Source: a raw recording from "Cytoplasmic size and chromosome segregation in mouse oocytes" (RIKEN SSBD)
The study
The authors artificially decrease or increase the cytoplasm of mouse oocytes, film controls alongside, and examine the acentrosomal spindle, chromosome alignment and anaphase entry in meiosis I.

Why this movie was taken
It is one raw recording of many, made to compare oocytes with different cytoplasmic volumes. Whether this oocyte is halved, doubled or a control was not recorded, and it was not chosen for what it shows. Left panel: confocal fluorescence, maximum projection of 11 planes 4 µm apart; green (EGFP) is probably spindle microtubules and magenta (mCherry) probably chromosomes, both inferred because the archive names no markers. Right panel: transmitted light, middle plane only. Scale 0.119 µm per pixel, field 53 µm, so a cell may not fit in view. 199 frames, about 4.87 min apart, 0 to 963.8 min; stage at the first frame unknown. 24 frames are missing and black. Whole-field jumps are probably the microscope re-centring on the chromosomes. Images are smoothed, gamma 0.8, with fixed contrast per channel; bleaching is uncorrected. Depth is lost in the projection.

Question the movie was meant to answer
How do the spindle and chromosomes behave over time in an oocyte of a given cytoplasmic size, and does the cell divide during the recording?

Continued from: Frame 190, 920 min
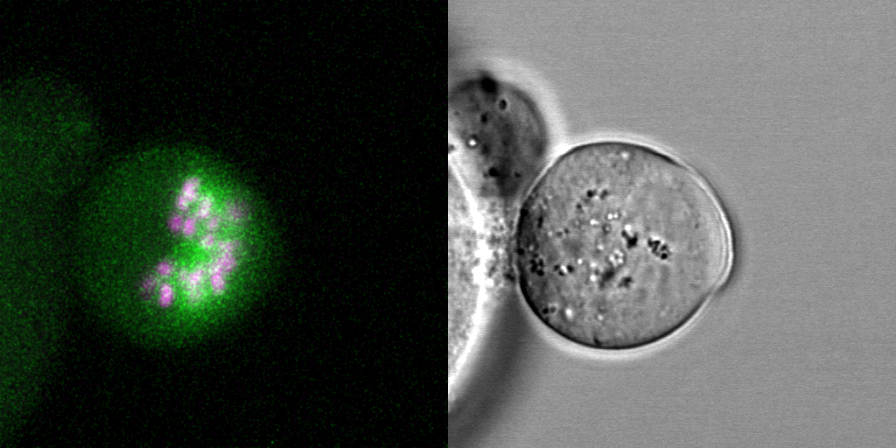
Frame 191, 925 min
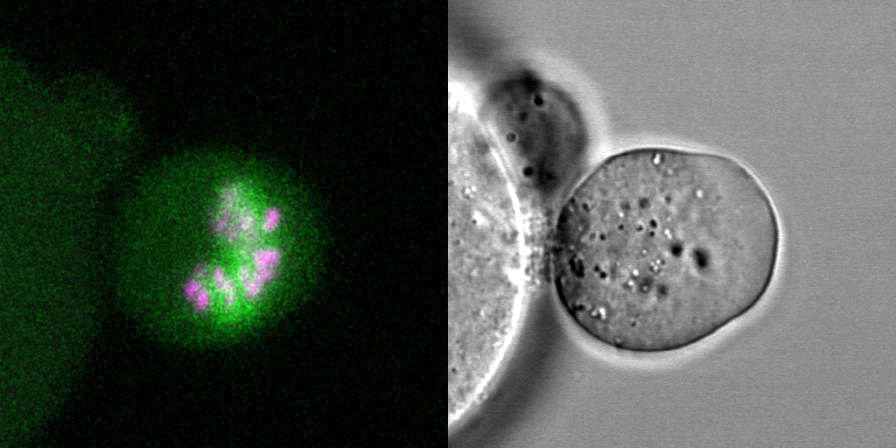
The polar body keeps its chromosomes in the same open arrangement, about 15 by 12 µm, around a poorly polarised microtubule array, so it has moved no closer to a plate. The oocyte and both smaller bodies shifted together, so most of the displacement is not movement within the polar body. One outer chromosome body now stands out more clearly from the crescent, but a fainter body occupied nearly the same place at 920 min. The chromosomes in the upper arm look dimmer and less distinct, probably because they lie at a different depth. The upper and lower groups remain joined by bodies between them, so anaphase II is not shown.

The smooth cap away from the oocyte has become a broader, granule-poor lobe with shallow shoulders on both sides. Cytoplasm may be spreading beneath a locally weaker cortex, but granules have changed focus too, so a new plane could contribute. The lobe did not clearly circle further, and its shoulders do not form a cleavage furrow.

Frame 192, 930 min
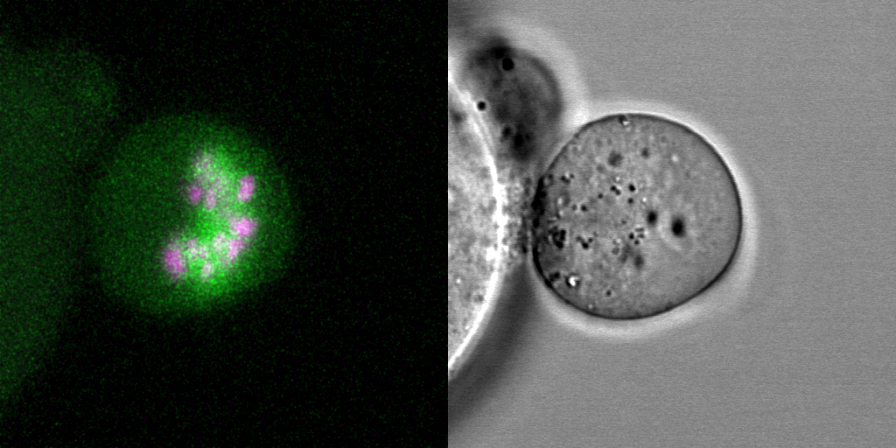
The polar body's outer lobe has gone from the focused margin within five minutes, leaving the body almost round, while its chromosomes still form no plate. The shoulders beside the lobe smoothed out. The two large dark granules and most chromosomes kept their positions relative to each other and to the oocyte, so the whole cell did not roll noticeably. Actomyosin may have reassembled under the lobe and drawn it back, as in other blebbing cells, or the lobe may have moved round the body to another depth, out of the single transmitted plane. The movie cannot tell these apart. Either way, it has again come and gone without cytokinesis, as earlier bulges did.

The chromosome crescent still spans about 15 by 11 µm around dense, poorly polarised microtubules. Two bodies in its upper arm are now distinct, and the pair at its end nearest the oocyte has merged into one patch. Small movements or changes in tilt could explain both. No two sets are separating, so anaphase II is not shown.

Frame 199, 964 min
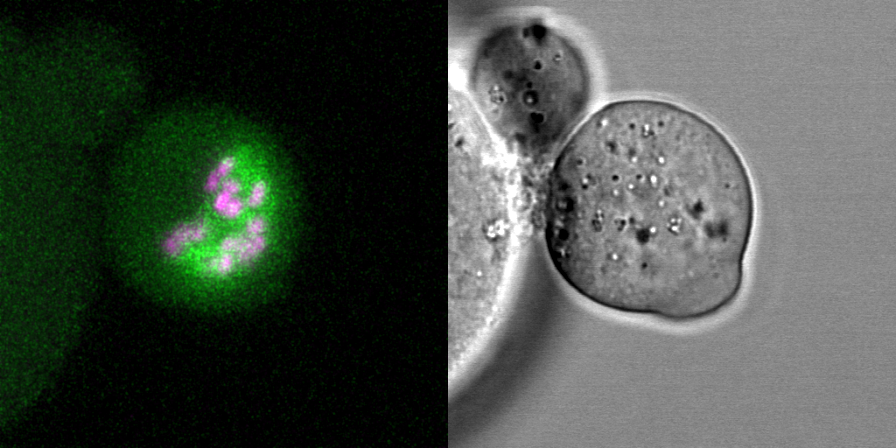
The polar body ends the recording still prometaphase-like, with its chromosomes in loose groups around dense microtubules that lack two clear poles. By 944 min the upper chromosomes had gathered into a compact inner cluster, and a gap of a few micrometres divided them from the lower ones. That gap did not widen steadily through 964 min, and the chromosomes now cover about 14 by 12 µm, so this is regrouping or tilt, not anaphase II. Unstable attachments and poor pole focusing probably still prevent a plate.

The cortex has not settled. A low shoulder came and went until 954 min; then between 959 and 964 min a smooth lobe about 12 µm wide appeared, notched on both sides. A faint rim outside the focused margin at 935 and 959 min suggests that lobes persist at another depth when the margin in focus looks round.

The oocyte divided once here, unequally; the polar body did not visibly divide again, and the oocyte's own chromosomes remain unseen.

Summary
This mouse oocyte sorted its microtubules into a spindle, apparently without centrosomes, separated its homologous chromosomes and divided unequally. At 0 min it was in early prometaphase, with chromosome clumps around a diffuse microtubule mass. The mass stretched to about 34 µm by 92 min, shortened to 21–23 µm, and was a barrel again by 190 min. Most bivalents congressed between 195 and 224 min, then kept shifting for two hours, probably while attachments were corrected. From about 214 min the spindle lay nearly parallel to the nearest cortex. Anaphase I came between 350 and 360 min, when the checkpoint had probably been satisfied and cohesin cleaved. Two cortical lobes rose by 365 min, and between 365 and 385 min the spindle swung end-on to the cortex, pushing one set into the polar body. Its bridge was gone by 467 min. The second lobe, without chromosomes, was probably shed as a separate fragment about 15 µm across.

Both chromosome sets then built new microtubule arrays without a visible nuclear outline. The view later followed what is probably the polar body. It formed an incomplete metaphase II-like plate around 691–774 min, while its spindle shortened from about 30 to about 20 µm. It lost the plate by 813–832 min and ended at 964 min prometaphase-like, with a restless cortex and no second division.

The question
The movie answers the question partly. The cell does divide: homologs are together at 350 min and apart at 360 min, the spindle is constricting at 385 min, a thin bridge remains at 448 min, and none is visible at 467 min. Complete membrane separation is not resolved. The spindle took hours to become stably bipolar, and chromosomes aligned around 200–224 min, roughly 130–150 min before anaphase.

The effect of cytoplasmic size is not answered. The projected outline is about 61–65 µm across in well-fitted frames, small for an intact oocyte and compatible with halving. Two other recordings show oocytes roughly as small and one near 90 µm, but no treatment is labelled. Nuclear envelope breakdown was missed, so total meiosis I duration is unknown. The oocyte's later chromosomes leave view by 550 min.

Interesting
1. The spindle entered anaphase I side-on to the cortex, raised two lobes and then rotated. Mouse anaphase II does this when furrowing and cortical attraction of both sets break symmetry (PMC8448345). The rotation is fairly certain in projection; the cause is not. It may also explain the large polar body, about 27 µm beside a roughly 62 µm oocyte, and the chromosome-free fragment. Three-dimensional tracking of spindle, F-actin and membrane in halved, control and doubled oocytes, with RhoA or Cdc42 perturbed, would test it.

2. The probable polar body made a plate, then lost it after its spindle shortened and did not recover. Its small cytoplasm may limit pole focusing, or cohesion or attachments may fail with time. Plate loss is fairly likely, since the spindle stayed short for almost four hours; the mechanism is a guess. Kinetochore and Mad2 labels, finer z-sections and counts of single chromatids would distinguish these.

3. A granule-poor bulge travelled about 40 degrees around the polar body's margin between 901 and 910 min, after similar shifts in the same direction at 876–881 and 896–901 min, and bulges recurred until 964 min. This may be circling blebbing promoted by chromatin. I am moderately sure of the movement, given one transmitted plane, and unsure of the cause. Membrane, F-actin and myosin imaging in three dimensions, with myosin or Ran inhibition, would test it.

